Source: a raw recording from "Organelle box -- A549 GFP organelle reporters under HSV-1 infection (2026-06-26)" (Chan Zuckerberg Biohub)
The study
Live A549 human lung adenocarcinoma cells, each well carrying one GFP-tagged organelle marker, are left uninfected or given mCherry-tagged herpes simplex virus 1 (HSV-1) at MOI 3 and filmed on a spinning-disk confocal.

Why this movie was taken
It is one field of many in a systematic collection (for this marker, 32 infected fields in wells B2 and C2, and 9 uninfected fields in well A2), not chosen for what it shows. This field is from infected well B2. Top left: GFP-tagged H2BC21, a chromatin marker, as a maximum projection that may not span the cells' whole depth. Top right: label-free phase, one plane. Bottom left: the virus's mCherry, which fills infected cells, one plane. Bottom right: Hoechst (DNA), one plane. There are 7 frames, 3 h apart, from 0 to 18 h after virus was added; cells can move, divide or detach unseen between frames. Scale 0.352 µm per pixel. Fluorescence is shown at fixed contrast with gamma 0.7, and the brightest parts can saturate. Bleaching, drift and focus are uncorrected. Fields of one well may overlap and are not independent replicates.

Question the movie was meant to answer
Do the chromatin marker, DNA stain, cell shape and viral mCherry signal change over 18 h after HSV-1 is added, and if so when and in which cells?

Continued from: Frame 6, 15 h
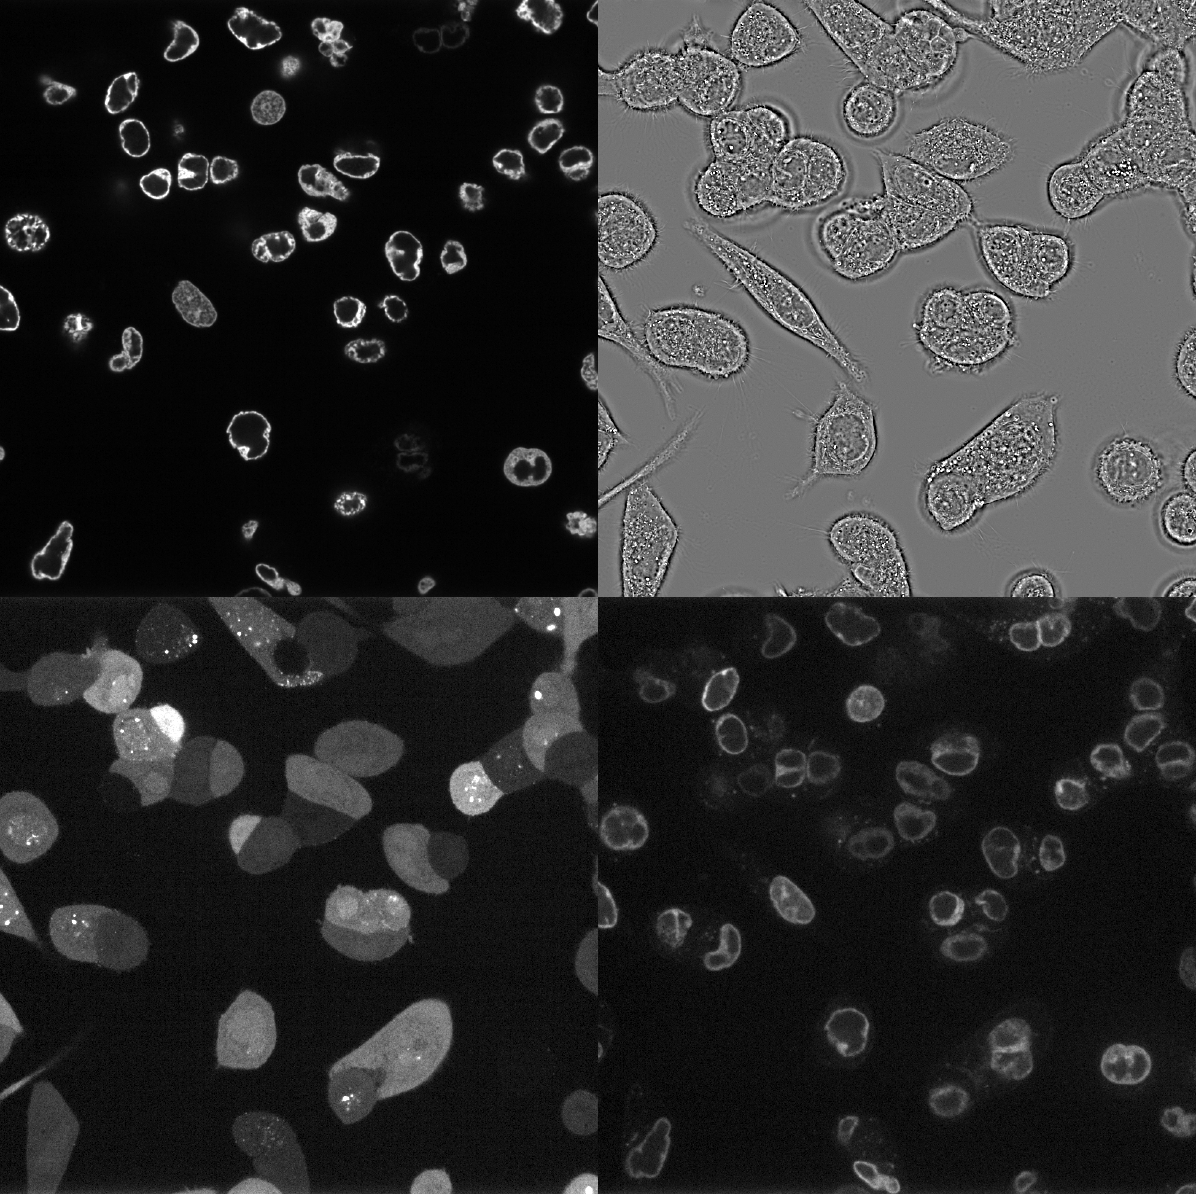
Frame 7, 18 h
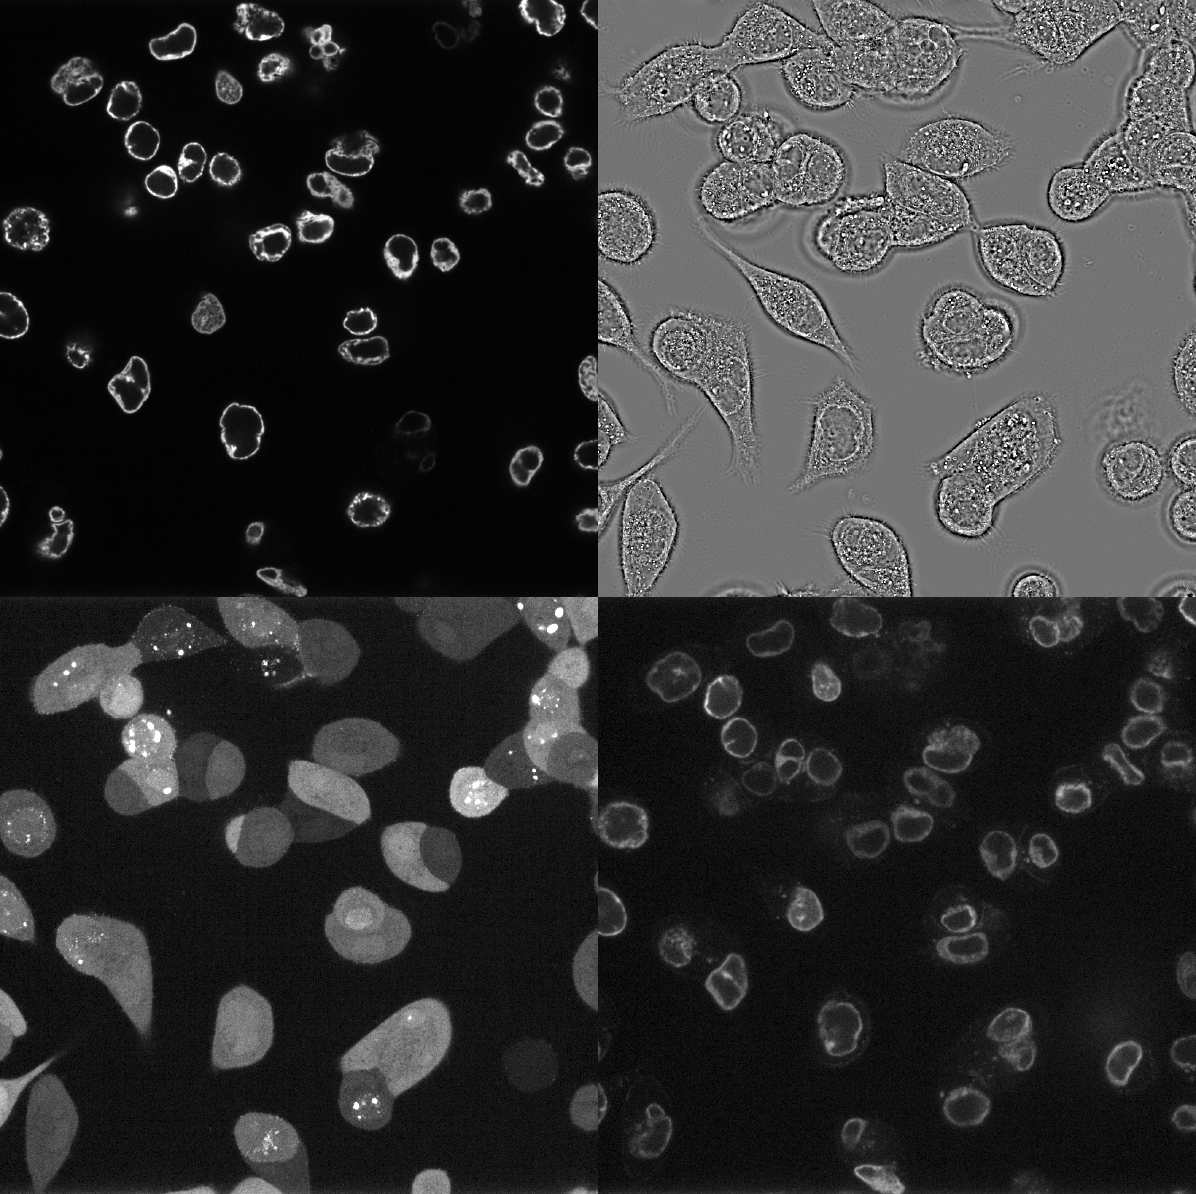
HSV-1's late cells are still advancing at 18 h, while most infected cells persist with hollow nuclei and some front-runners now barely brighten. The delayed rounded cell completes the sequence: its cavitated chromatin is now a thin rim and faint mCherry fills its body, so in this cell large-scale displacement came before more than a trace of reporter. The central spindle cell still lacks clear mCherry and keeps textured chromatin, although it has shortened. The other rounded cell has probably joined the upper cluster, also dark and textured.

In the left oval pair, the sharp mCherry step has vanished: two nuclei now lie in one evenly filled, tapered body. This suggests cell fusion, so my earlier inference against it may not hold here, though the dimmer partner could have caught up. In the central trio, most of the step between the bright pair and the dimmer cell has also gone, and only two nuclei are sharp. The trio's total mCherry has hardly changed and a Hoechst haze lies beside them, so the third nucleus has probably left the imaged plane rather than the cell detaching. Other touching cells keep sharp steps.

Puncta have enlarged in several cells, but others now carry more and finer ones, so growth is not one-way. The brightest small cell at 15 h is gone, by detachment, bursting or movement. Uninfected fields spread rather than retract by this time, so the overall rounding goes with infection, though not every cell's shape change need.

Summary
HSV-1 turns the host nucleus into a viral replication site, and in this field it did so cell by cell over 18 h. At 0 h, A549 cells were mostly spread, with finely textured chromatin and no mCherry. At 3 h, one binucleate cell became faintly positive, with H2B and Hoechst forming rims around darker interiors. By 6 h, about a dozen nuclei had cavities or shells, many in cells with little or no mCherry, and the sheet was pulling apart. The reporter had spread to well over a dozen cells by 9 h and most cells by 12 h. Cell cover fell from about 89% of the field to about 65%, though some rounded cells later respread. At 15 h most early cells were still brightening, more slowly; by 18 h some had nearly levelled off while late ones progressed.

Because H2B and Hoechst move to the rim together, packaged host DNA is displaced, not just tagged histone. From other work, expanding replication compartments push H2B and DNA to the nuclear periphery (PMC6832731), but no viral DNA or protein marker here identifies them. Most infected cells remained in place at 18 h.

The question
This movie largely answers the question. All four readouts change, and the changes are staggered. Chromatin and Hoechst reorganise in one cell at 3 h, many by 6–9 h and most by 12–18 h. Strong mCherry often follows. The clearest case is the delayed rounded cell, cavitated with only a trace of mCherry at 15 h, then rimmed and faintly positive at 18 h. One central spindle cell keeps textured chromatin and no clear mCherry throughout. Two uninfected fields show no mCherry, virtually no hollow nuclei, continuing mitosis and rising cell cover, so hollowing and overall retraction go with infection. Hoechst dimming alone does not, because it occurs in those fields too. Rounding also occurs in cells without visible mCherry and can reverse, so it is not a marker of infection in a single cell. Two other infected fields, one in a second well, follow the same course. Three-hour gaps and single-plane mCherry limit timing.

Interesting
1. mCherry forms fine speckles, then often fewer, larger puncta, mostly over hollow nuclei (6–18 h), yet some cells with large puncta later gain finer ones. They could be viral protein or capsid assemblies, or reporter aggregates. I am confident they appear, but unsure of coalescence or nuclear location. Minute-scale z-stacks, photobleaching recovery, and capsid and ICP8 staining would test this.

2. The left oval pair has a sharp mCherry step at 15 h but one evenly filled, tapered body with two nuclei at 18 h, and the central trio loses most of its step in the same interval. Virus-induced fusion is plausible, with moderate to low confidence, since the dimmer cells could have caught up. Membrane labelling, mixed cytoplasmic dyes and faster imaging would decide.

3. The central spindle cell holds out, and the delayed rounded cell, among the brightest in Hoechst from 0 h, starts late. At MOI 3, about 5% of cells could escape the initial inoculum. Cell-cycle stage is disputed as a cause: one single-cell study reports an effect (PMC6570482), another large overlap in viral expression between phases (PMC10374626). Antiviral signalling was confined to rare abortively infected cells (PMC6570482). The delay is clear; its cause is a guess. Cell-cycle and interferon reporters, with labelled incoming genomes, would separate missed entry from blocked expression.

